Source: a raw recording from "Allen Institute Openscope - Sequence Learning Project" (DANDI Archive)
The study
Head-fixed mice on a running wheel passively watch three 2 s natural movie clips (A, B, C) while a multi-plane two-photon microscope images four visual cortical areas at two depths each. It asks whether cortical neurons come to predict a learned sequence, and whether this is common to several areas.

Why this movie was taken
It is one excerpt of many, from a random-order session with no earlier A-B-C training on record; it was not chosen for its content. Awake male mouse 690567 (140 days, Cux2-CreERT2;Camk2a-tTA;Ai93) expresses GCaMP6f in upper-layer excitatory neurons (brighter when a cell fires). Area LM, 165 µm deep, 34 min into the session. Left: fluorescence, fixed contrast. Right: dF/F against each pixel's median in this clip, 0% (black) to +44% (white); flickering speckle is noise. 142 frames, about 0.42 s apart, 0-59.32 s, each averaging 4 raw frames, so fast events are blurred; motion-corrected, smoothed, 1.21 µm pixels. Onsets (s): A -1.2, 4.8, 6.8, 8.8, 24.8, 28.8, 32.8, 42.8, 52.8; B 18.8, 26.8, 34.8, 40.8, 54.8, 56.8, 58.8; C 2.8, 20.8, 30.8, 36.8, 38.8, 46.8; grey 0.8, 10.8-16.8 (four), 22.8, 44.8, 48.8, 50.8. Recorded running speed is 0 throughout.

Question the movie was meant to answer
Does fluorescence change in this LM field, where and when, and is any change related to the clips or grey screen?

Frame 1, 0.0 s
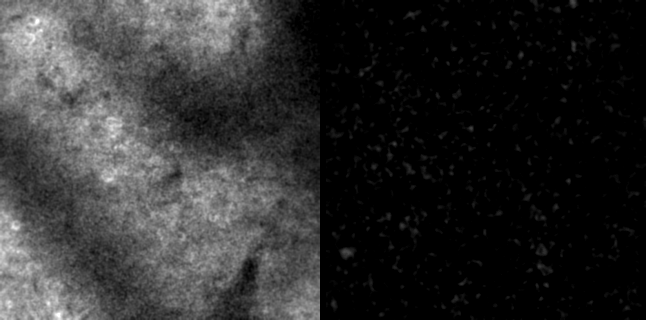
This is layer 2/3 of the lateromedial area (LM), a higher visual area that gets much of its drive from V1. Its Cux2-lineage pyramidal neurons carry GCaMP6f: spikes open voltage-gated calcium channels, calcium binds the sensor, and fluorescence rises within tens to hundreds of milliseconds. It then falls quickly as calcium is cleared; in V1 of other mice GCaMP6f halves in roughly 0.14-0.35 s after the last peak (PMC4177405), so one burst should fill only one or two of these frames. Somata report individual cells' firing, while the diffuse glow between them is neuropil, the pooled signal of many dendrites and axons. The broad, dark diagonal bands are probably shadows of overlying surface vessels, whose blood absorbs and scatters light; cells beneath them are poorly sampled, so silence there means little.

In other work, visual cortical neurons answer natural movies sparsely, in brief well-timed episodes whose strength varies from trial to trial (PMC8397750, in V1). With random clip order and no recorded A-B-C training, this excerpt can mainly probe sensory responses and spontaneous activity, rather than learned prediction.

The mouse is stationary and 1.2 s into clip A. The network is near its resting level: a few somata stand out as small bright spots or rings in the raw image, yet dF/F is almost entirely noise. One faint compact patch near the lower-left vessel shadow could be a weakly active cell or process. Resting brightness alone, which also reflects sensor expression, does not show firing.

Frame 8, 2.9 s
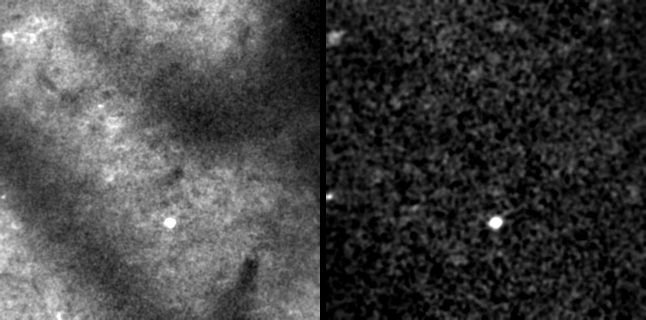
A few LM pyramidal neurons fire one after another, and the strongest activity builds from the grey screen into the start of clip C. One soma below the centre is detectable by 2.5 s and bright by 2.9 s, a compact spot above the 44% display ceiling that suggests a spike burst. Its rise began before C started at 2.8 s, so C cannot have triggered the onset. C may have added to it, but 0.1 s is barely enough for visual input to reach LM, so spontaneous or delayed activity is likelier. A different spot about a soma or two away lit faintly at 2.1 s and faded. Two others, at the left edge and in the upper-left corner, are active at 2.9 s; an upper-left cell flashed only at 0.4 s, late in clip A.

The diffuse signal also climbs from about 2.1 s, while the screen is still a constant grey, so spreading neuropil activity is the likelier source of that first rise. Its further step at 2.9 s coincides with the screen changing to C, when light from the screen reaching the detector could add to it. The faint lower-left patch at 0.0 s did not persist.

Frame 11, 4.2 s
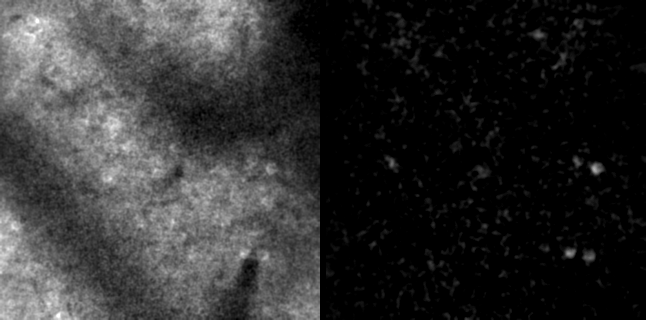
Successive small groups of LM neurons fire as clip C plays, then the activity subsides before the clip ends. The soma that peaked at 2.9 s is almost back to baseline by 3.4 s, so its firing had stopped and its calcium cleared within one frame, as expected for GCaMP6f. By 3.4 s, 0.6 s into C, two cells near the top are bright. One, with a short process probably belonging to its dendrite, stays bright to 3.8 s, while the other has faded. Three cells along the right side peak at 3.8 s, the topmost with a thin trailing, probably dendritic process, and lose most of their signal within 0.4 s. By 4.2 s two of these persist dimly, and another cell glows across the small dark vessel-like shadow.

This relay could follow changing movie features, but one showing cannot exclude spontaneous firing; repeats of C can test it.

The background falls across the whole field by 4.2 s, 1.4 s into C. A drop this uniform and fast need not be neural: the movie may simply have become darker, so that less screen light reaches the detector.

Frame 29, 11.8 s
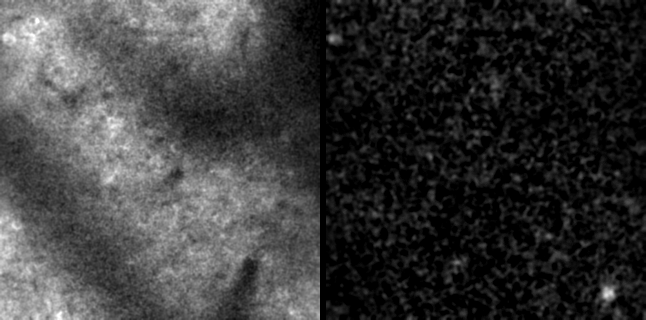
LM neurons now show the first hints of activity locked to moments within clip A, though A does not drive them every time. At 5.5 s, 0.7 s into A, an upper-left soma and a central soma exceed the display ceiling, probably from spike bursts. The central one has faint branching processes, probably dendrites carrying calcium. Both cells glow again, more weakly, at 9.3 s, 0.5 s into the third of these As. A different upper-left neuron is active at 6.3-6.7 s and 10.5 s, 1.5-1.9 and 1.7 s into A, and it is the same cell that flashed late in A at 0.4 s. In the A between, from 6.8 s, neither the early upper-left cell nor the late cell fires.

Such early and late cells suggest tuning to different clip features with strong trial-to-trial variability; chance is not yet excluded. The weaker early response could reflect adaptation, variability or sampling at a different point.

From 8.4 to 8.8 s the neuropil in the lower part of the field brightens together with several somata near its bottom edge, while the upper part stays lower. This local wave begins 1.6 s into A, before the next A starts, and its patchiness marks it as tissue activity.

At 11.8 s, 1.0 s into grey, the A cells are silent, but a lower-right cell and one at the upper-left edge glow, so some firing continues without a movie. The slight diffuse rise on a constant screen is probably neuropil activity.

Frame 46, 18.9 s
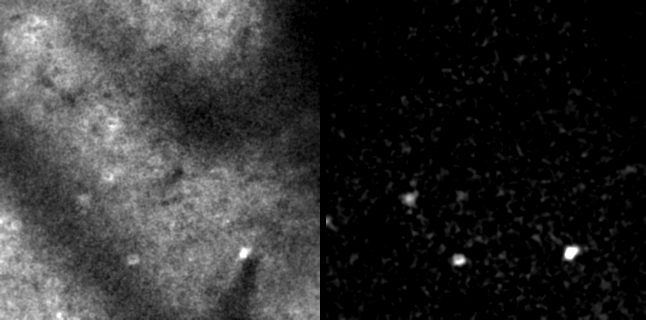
The LM network keeps firing through about 8 s of grey screen, with different neurons taking turns. The two cells active at 11.8 s still glow at 13.0 s but are quiet by 14.3 s. A lower-central soma, barely visible at 11.8 s, bursts repeatedly: it first flares at 13.9 s, dims, is bright from 14.7 to 16.4 s, fades by 16.8-17.7 s, flares again at 18.1-18.5 s and is already weaker at 18.9 s. Calcium clears too fast here for one burst to explain this. A cell beside the lower-left vessel shadow is bright at 14.7 s, glows at 15.1 s, dims, and returns at 18.9 s.

The brightest cell now, at the tip of the small dark shadow, glowed weakly at 16.4 s. Clip B began only 0.1 s ago, so these signals probably reflect ongoing recurrent or state-related activity rather than B. Such recurrent firing without a movie means that repeats within A must be judged against this background.

The diffuse signal rises at 13.0 s and is low by 14.3 s on an unchanging grey screen, which neuropil activity best explains. Its drop at 18.9 s is different: it coincides with the change from grey to B, so a darker screen may contribute.

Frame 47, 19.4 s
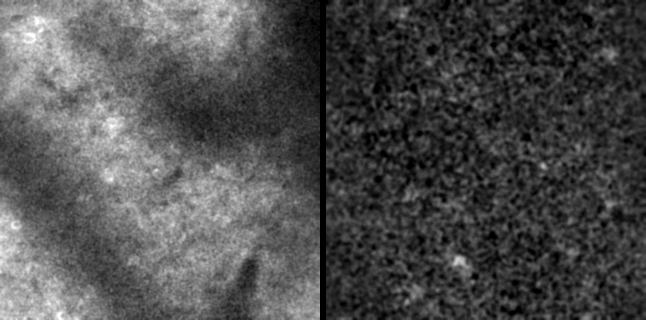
As clip B starts, the LM cells that had been brightest stop firing and no soma yet shows a strong new response. The soma at the tip of the small shadow drops from above the display ceiling to near background in one 0.4 s frame, the cell beside the lower-left shadow nearly disappears, and the lower-central soma halves before fading. Resting somata keep their contrast over the same frame, so a focus shift is unlikely; spiking has stopped and GCaMP6f is releasing its calcium.

At the same time, 0.6 s into B, the background jumps by about a tenth across nearly the whole field. It would be tempting to read this as neuropil driven by B, but the added signal is only modestly larger in bright tissue than in vessel-shadowed tissue half as bright. Neuropil fluorescence should scale with local resting brightness, whereas light from the screen reaching the detector would add nearly equally everywhere. Screen light is therefore the likelier main source, with a smaller neuropil part possible.

A tiny central spot could be a process or noise.

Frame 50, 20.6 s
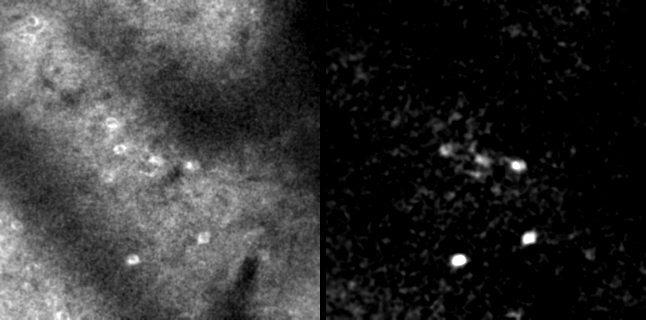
Late in clip B, LM activity returns as a sparse, changing set of pyramidal cells. The lower-central soma fades almost to background by 19.8 s, then exceeds the display ceiling at 20.2 and 20.6 s, so it has begun another burst like those it produced on grey. A cell beside the large upper-right shadow is bright only at 20.2 s. By 20.6 s, 1.8 s into B, two others are strong, one central and one to the right of the lower-central soma, with weaker neighbours beside the central one. These appearances survive subtraction of the background, so they are firing, not a by-product of it.

These cells could be responding to late features of B, but the lower-central soma was also active during grey, and later showings of B must test the others.

The background collapses between 20.2 and 20.6 s, before B ends, by almost the same amount in vessel shadows and in bright tissue. That favours the screen darkening over neuropil falling silent. Resting rings look sharper only because less added light leaves less noise; their contrast is unchanged, so there is no sign that the focus or position of the tissue moved.

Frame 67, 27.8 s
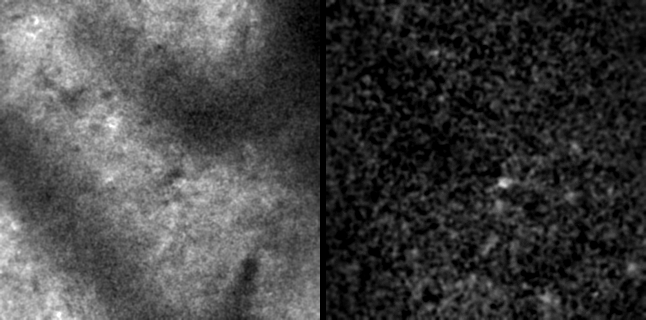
LM activity carries over briefly from B, thins out in the gap between clips, then returns as small groups of cells during A. At 21.0 and 21.5 s, early in C, central-left somata take over from the late-B group. By 21.9 s, 1.1 s into C, the late-B group is nearly gone and an upper-left edge cell exceeds the display ceiling; this cell also glowed at the start of the first C, but on grey too. The three right-side cells that peaked 1.0 s into the first C are not strongly repeated.

During grey, 23.1 and 24.4 s are almost silent, unlike the long grey period, with only a lower-left and an upper cell glowing in between. Ongoing firing without a movie is therefore intermittent.

The upper-left early-A soma lights 0.4 s into A and persists dimly to 0.9 s. The other upper-left cell glows at 0.9 s and again 1.7 s in, alongside cells near and within the upper-right shadow. These are the same early-A and late-A cells as before, so the case for locking strengthens, although the late cell is not perfectly confined to one phase.

At 27.8 s, 1.0 s into B, a central spot stands out at the place where a small cell glowed 1.0 s into the first B, a first sign of mid-B tuning. The background has risen as in the first B, again fitting screen light better than tissue movement.

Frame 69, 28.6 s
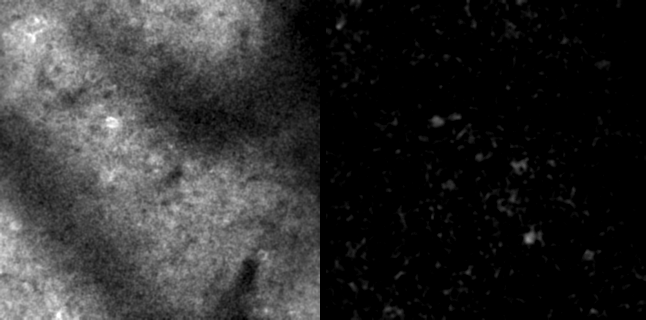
LM activity shifts between cells late in clip B, and some cells return at the phase where they fired in the first B. The central spot of 27.8 s is gone by 28.2 s, 1.4 s into B, when one left-central pyramidal soma exceeds the display ceiling. The cell beside the upper-right shadow also lights, weakly, at the same 1.4 s phase as at 20.2 s, together with a few other dim cells. By 28.6 s the left-central soma is a ring with only weak dF/F, as expected once a brief burst ends.

At 28.6 s, 1.8 s into B, the cell to the right of the lower-central position fires again. It occupies the same place as the late-B cell of 20.6 s and fires at the same phase, though dimmer, which supports late-B tuning. A weaker central cluster and a faint cell at the small shadow's tip accompany it.

The background collapses between 1.4 and 1.8 s into both Bs. The same clip phase and the even size of the change again point to the movie itself, most likely its changing brightness leaking into the detector, rather than to a neural or mechanical event.

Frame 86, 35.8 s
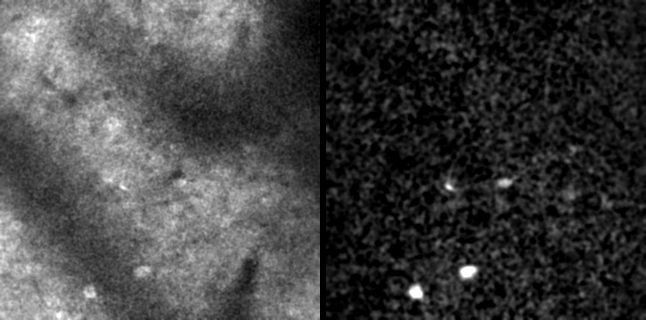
LM's upper-layer neurons keep firing in brief, changing groups, and only some of the timing recurs. At 29.9 s, 1.1 s into A, the field is nearly silent, as at similar phases of some earlier As. At 31.1 s, 0.3 s into C, a top soma exceeds the display ceiling beside a weaker neighbour, while a left-edge cell also glows. The top soma lies about a soma's width from the cell that fired early in the first C and is a different neuron; the earlier one is barely above background, so early-C tuning gains little. A cell to the right of the small shadow's tip was already firing at 30.7 s, before C began, and is not the cell seen at the tip during grey.

Near the end of the next A an upper-left cell lights at 34.5 s and brightens at 34.9 s as B begins, but it sits well below the late-A cell, which stays silent in this A and was silent in the A before. The early-A soma manages only a faint ring at 33.2 s. A's cells are therefore variable rather than obligatory responders. A lower-right cell that fired 1.3 s into A at 10.1 s does fire again at 34.1 s, at the same phase.

At 35.8 s, 1.0 s into B, two lower somata are very bright and two central spots glow. One of the spots has now appeared 1.0 s into three Bs. The background is raised for a third B, as screen light would predict.

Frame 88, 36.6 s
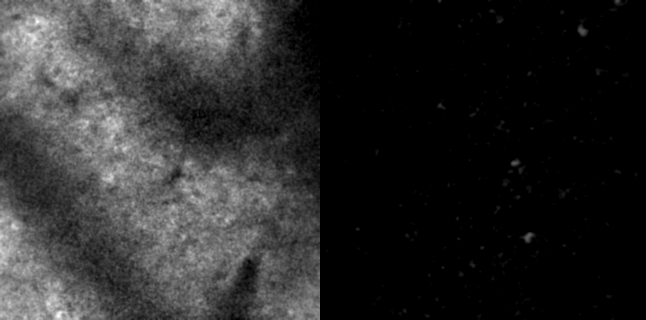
Late in clip B, LM switches from its mid-clip cells to another sparse group that includes the late-B pair. The two lower somata lose nearly all their signal by 36.2 s, 1.4 s into B, while the two central spots fade more slowly. Resting structure keeps its contrast, so this is firing that has ended and calcium that has cleared.

By 36.6 s, 1.8 s into B, a central cell with weak neighbours and another to its lower right stand above a nearly dark field. They lie where the late-B pair lay at 20.6 s, and the lower-right one also fired at 28.6 s, so late-B tuning gains support, though these signals are dim and shrink from showing to showing. An upper-right cell also glows.

The background collapses between 1.4 and 1.8 s for a third B, at the same phase as before, which still fits a darkening screen. However, these Bs began exactly 8 s apart, so a slow rhythm, neural or mechanical, could mimic locking; a B that breaks that spacing could test it.

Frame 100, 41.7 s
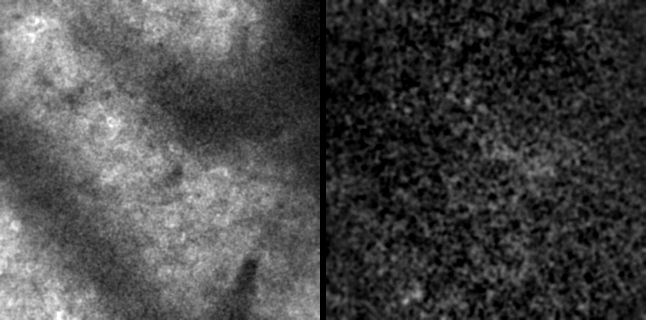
LM reaches its fourth B, which breaks the 8 s spacing, after a cell has fired strongly at the end of the Cs. A soma just above the small shadow exceeds the display ceiling at 38.7 s, 1.9 s into the first of these Cs, fades, and flares again at 40.8 s as the second C gives way to B. The same cell glowed at 4.6 s, 1.8 s into the first C of the movie. It is distinct from the cell at the shadow's tip and is a candidate late-C responder; B is too recent to have driven it.

The two Cs otherwise recruit mostly different cells. One lower-left soma reaches the display ceiling 0.6 s into the first and is gone by 38.3 s; two upper-left cells light 0.3 s into the second. The top cell that fired early in the first C of the movie returns weakly at 39.5 s, 0.7 s into the second, so early-C tuning stays alive but modest.

At 40.8 s the background is low; by 41.7 s, 0.9 s into B, it is raised across the field, so a slow 8 s rhythm is now unlikely and the link to the clip is firm. Most of the rise is even, as screen light would be, but an extra glow in the centre is local and may be real neuropil. Only a faint lower-left patch stands out among the somata, so the strong mid-B somata of 35.8 s are not repeated here.

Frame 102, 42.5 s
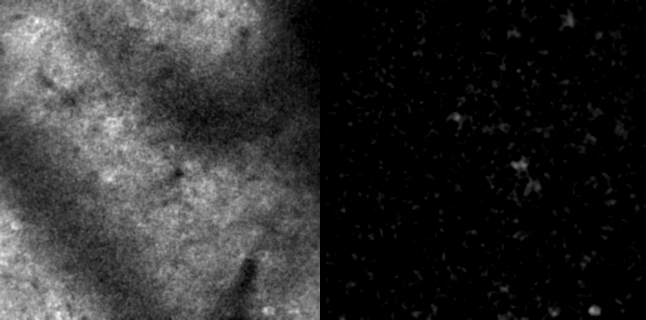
LM passes through mid to late B a fourth time, and some of its mid-B cells return. At 42.1 s, 1.3 s into B, small spots light at the top right, centre, right side and lower centre. The central one is the cell seen about 1.0 s into the first three Bs, and a cell at the bottom edge fired at this same phase at 28.2 s. Most fade within 0.4 s, with the top-right cell persisting dimly. By 42.5 s a central pair glows, one member already visible as a faint branched patch, and a new soma appears to the right of the small shadow. One of the pair lies where the central late-B cell lay at 20.6 and 36.6 s, but its lower-right partner is silent this time, so late-B tuning is real at best in part and variable.

The background is still raised at 42.1 s and collapses by 42.5 s, 1.7 s in. Because this B broke the 8 s spacing, the repeat ties the collapse to B. It is even across tissue of different brightness and arrives without displacement of the tissue, so it most likely follows the brightness of the screen; it should not be counted as a population response.

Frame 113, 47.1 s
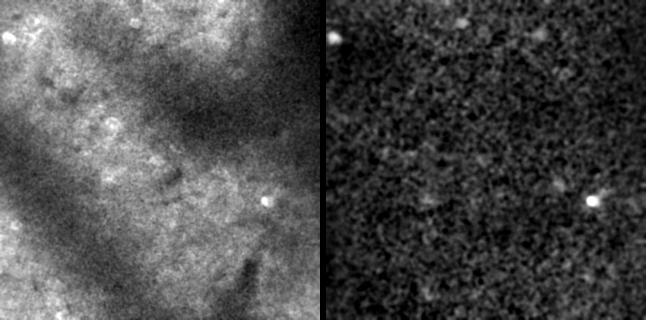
LM repeats its early-to-late handover within clip A, then fires strongly on grey before C begins. The upper-left early-A soma is bright 0.5 s into A, and the other upper-left cell exceeds the display ceiling at 1.8 s, with a faint probable dendrite. These are the earlier A cells, so the late-A response has now recurred in several As at a nearly constant phase, making chance less likely. Between them, 1.4 s into A, a lower-left soma and a lower-right group burst at 44.2 s and largely fade within 0.4 s. The lower-right cell fired at this same phase at 10.1 and 34.1 s, and the lower-left soma at 26.1 s, so a middle step of the sequence also recurs.

The background reaches its lowest late in A, probably because the screen is then dark, and its later rise on constant grey at 46.3 s is more likely neuropil. At 46.3 s, top, upper-left and lower-right somata are also bright. The top cell lies far from the early-C candidate, so its firing does not weigh against that cell.

The left-edge cell brightens at 46.7 s, still on grey, and is already a little dimmer at 47.1 s, 0.3 s into C, so C did not start it. A right-side soma now dominates; it also fired 0.6-1.0 s into the first C, which makes a C response possible, though spontaneous bursting remains a rival.

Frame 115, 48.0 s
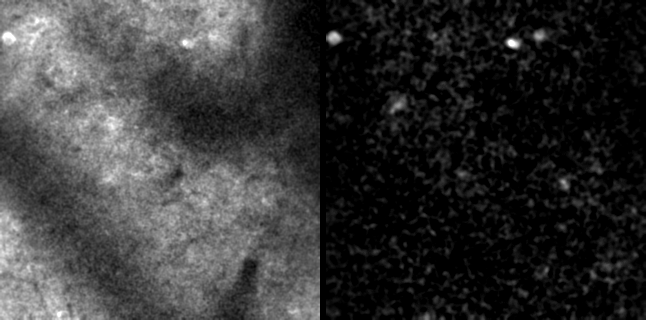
LM recruits a fresh small group of pyramidal cells about 0.7 s into clip C. By 47.5 s two neighbouring somata near the top exceed the display ceiling, only one having been faintly visible at 47.1 s, and a central-left soma lights up. The background hardly changes as they appear, so these are spike bursts. The one faintly visible first is the cell that fired 0.6-1.0 s into the first C and weakly at 39.5 s, so early-C tuning regains support for this single neuron. Its neighbour was silent in the first C and only weak at 31.1 s, so the two are not a fixed pair.

By 48.0 s, 1.2 s into C, the neighbour stays bright while the recurring cell dims. The central-left and dominant right-side signals are essentially gone, yet the left-edge cell persists, having started on grey. The background has collapsed, much as it did midway through the first C. As in B, this clip-locked fall is even across the field and probably reports the screen darkening rather than neuropil drive ending.

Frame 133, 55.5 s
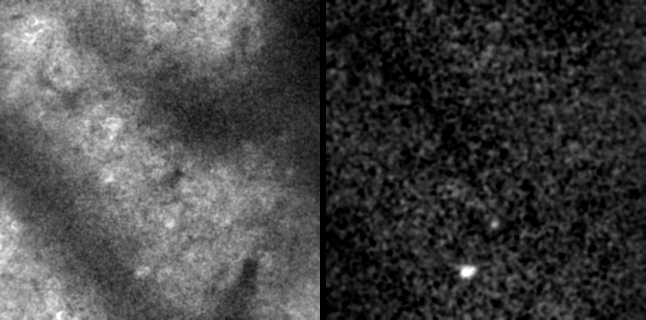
LM keeps firing on grey, then quiets as clip A runs. At 48.8 s, just as C gives way to grey, the soma above the small shadow fires again; it was also active at the ends of Cs at 38.7 and 40.8 s, so its late-C timing recurs. The top cells of 48.0 s are silent by 49.2 s, when a lower-left soma is active. At 50.5 s two upper-left pyramidal somata exceed the display ceiling amid neuropil raised only in that corner of the field, a local event on a constant screen. By 51.7 s one persists dimly, the other is gone, and left-edge and right-side cells have taken over. This turnover without a movie probably reflects recurrent activity; neither upper-left soma is one of the two A cells.

The field is almost silent 0.2 s into A. The early-A soma returns at 53.4 s, 0.6 s in, but the late-A cell stays silent through 54.7 s, 1.9 s in. At 54.3 s, 1.5 s in, a right-side ring glows that also fired 1.5 s into A at 6.3 s. The background is very low, as late in previous As, probably because the clip is dark there.

At 55.5 s, 0.7 s into B, the background has risen again. The very bright lower-central soma is the one that fired at 35.3-35.8 s, 0.5-1.0 s into B, and not the nearby soma that burst on grey, so one mid-B response has now recurred.

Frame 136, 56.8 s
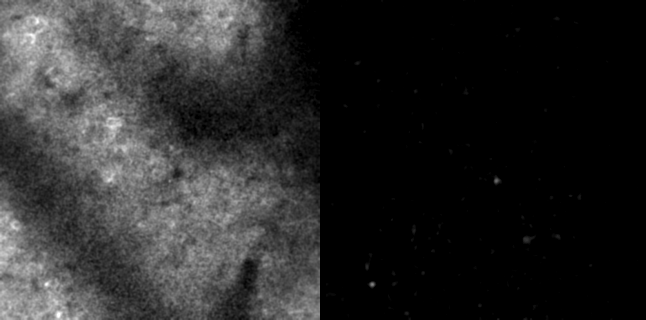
LM passes through mid to late B a fifth time while its active cells turn over. The very bright lower-central soma falls to background by 56.0 s, 1.2 s into B, consistent with a burst ending and calcium clearing within a frame. A left-central cell lights then and persists dimly at 56.4 s. It is the left-hand of the two central spots of 35.8 s and was also weakly active 1.4 s into B at 28.2 s, so it has fired between 0.5 and 1.6 s into three Bs. This is a second recurring mid-B cell.

The background eases, then collapses between 1.6 and 2.0 s into B. The cell-poor vessel shadows darken by nearly as many counts as the bright tissue, which neuropil cannot easily do and which a darkening screen would. The separate, brightness-scaled fluctuations seen on constant grey are better candidates for neuropil.

At 56.8 s the lower-right late-B cell is faintly active, as it was at 56.4 s, while the central spot beside it is not the earlier central member. The next B is only starting, so it cannot have caused them.

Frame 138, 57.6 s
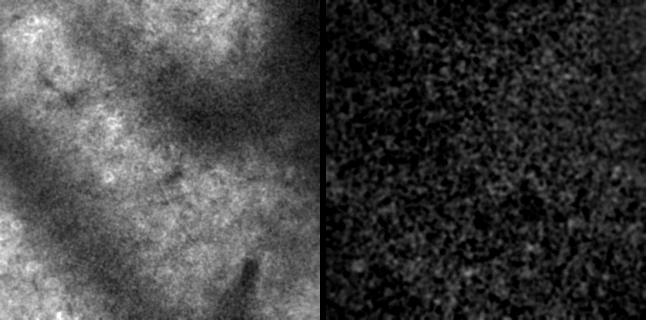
LM begins a second B straight after the first with almost no somatic firing. The central and lower-left spots fade by 57.2 s and are lost by 57.6 s, probably because firing stopped. No soma responds strongly; the lower-central cell that fired at this phase at 35.3 and 55.5 s stays near background, so B recruits it on some showings only.

The background climbs again even so: the nearly dark field of 56.8 s brightens modestly 0.4 s into B and further at 0.8 s. Every B sampled at about 0.8 s has now shown a raised background, here without active somata and without grey or another clip before it. The cell-poor vessel shadows brighten too. Together these make a synchronised burst of neuropil unlikely as the main cause and favour light from the screen.

Resting rings look softer, but their contrast and the outline of a small dark gap near the centre, probably a capillary, are unchanged within the noise. There is thus no good sign that the tissue shifts at each B.

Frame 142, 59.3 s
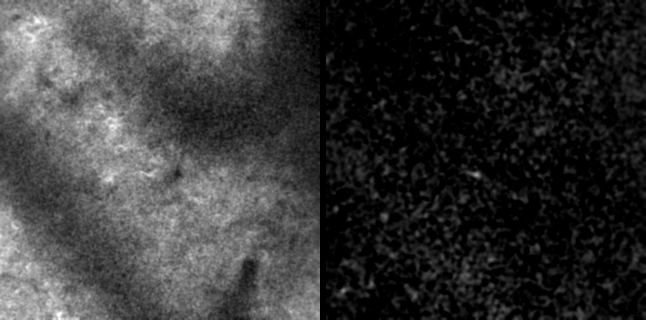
LM passes through late B a sixth time, now with clearer somatic firing. At 58.1 s, 1.3 s into B, only faint spots stand out; by 58.5 s, 1.7 s in, several pyramidal somata are bright. A central cell and one to the right of the lower-central soma are the pair of 20.6 s, firing at nearly the same phase, which strengthens late-B tuning. The lower-central soma that burst on grey is active again too. Thin processes, probably dendrites, appear beside the right-hand cell.

By 58.9 s these cells have dimmed and a soma beside the small shadow's tip dominates. The next B is only 0.1 s old, so it did not trigger this cell, which is gone by 59.3 s, when a sharp central process appears.

The background falls by 58.5 s, collapses by 58.9 s and is rising again at 59.3 s, 0.5 s into the next B, repeating the clip's own cycle. The tissue stays in place and keeps its contrast through this cycle, so movement is not needed to explain it; changing screen brightness is the simplest account.

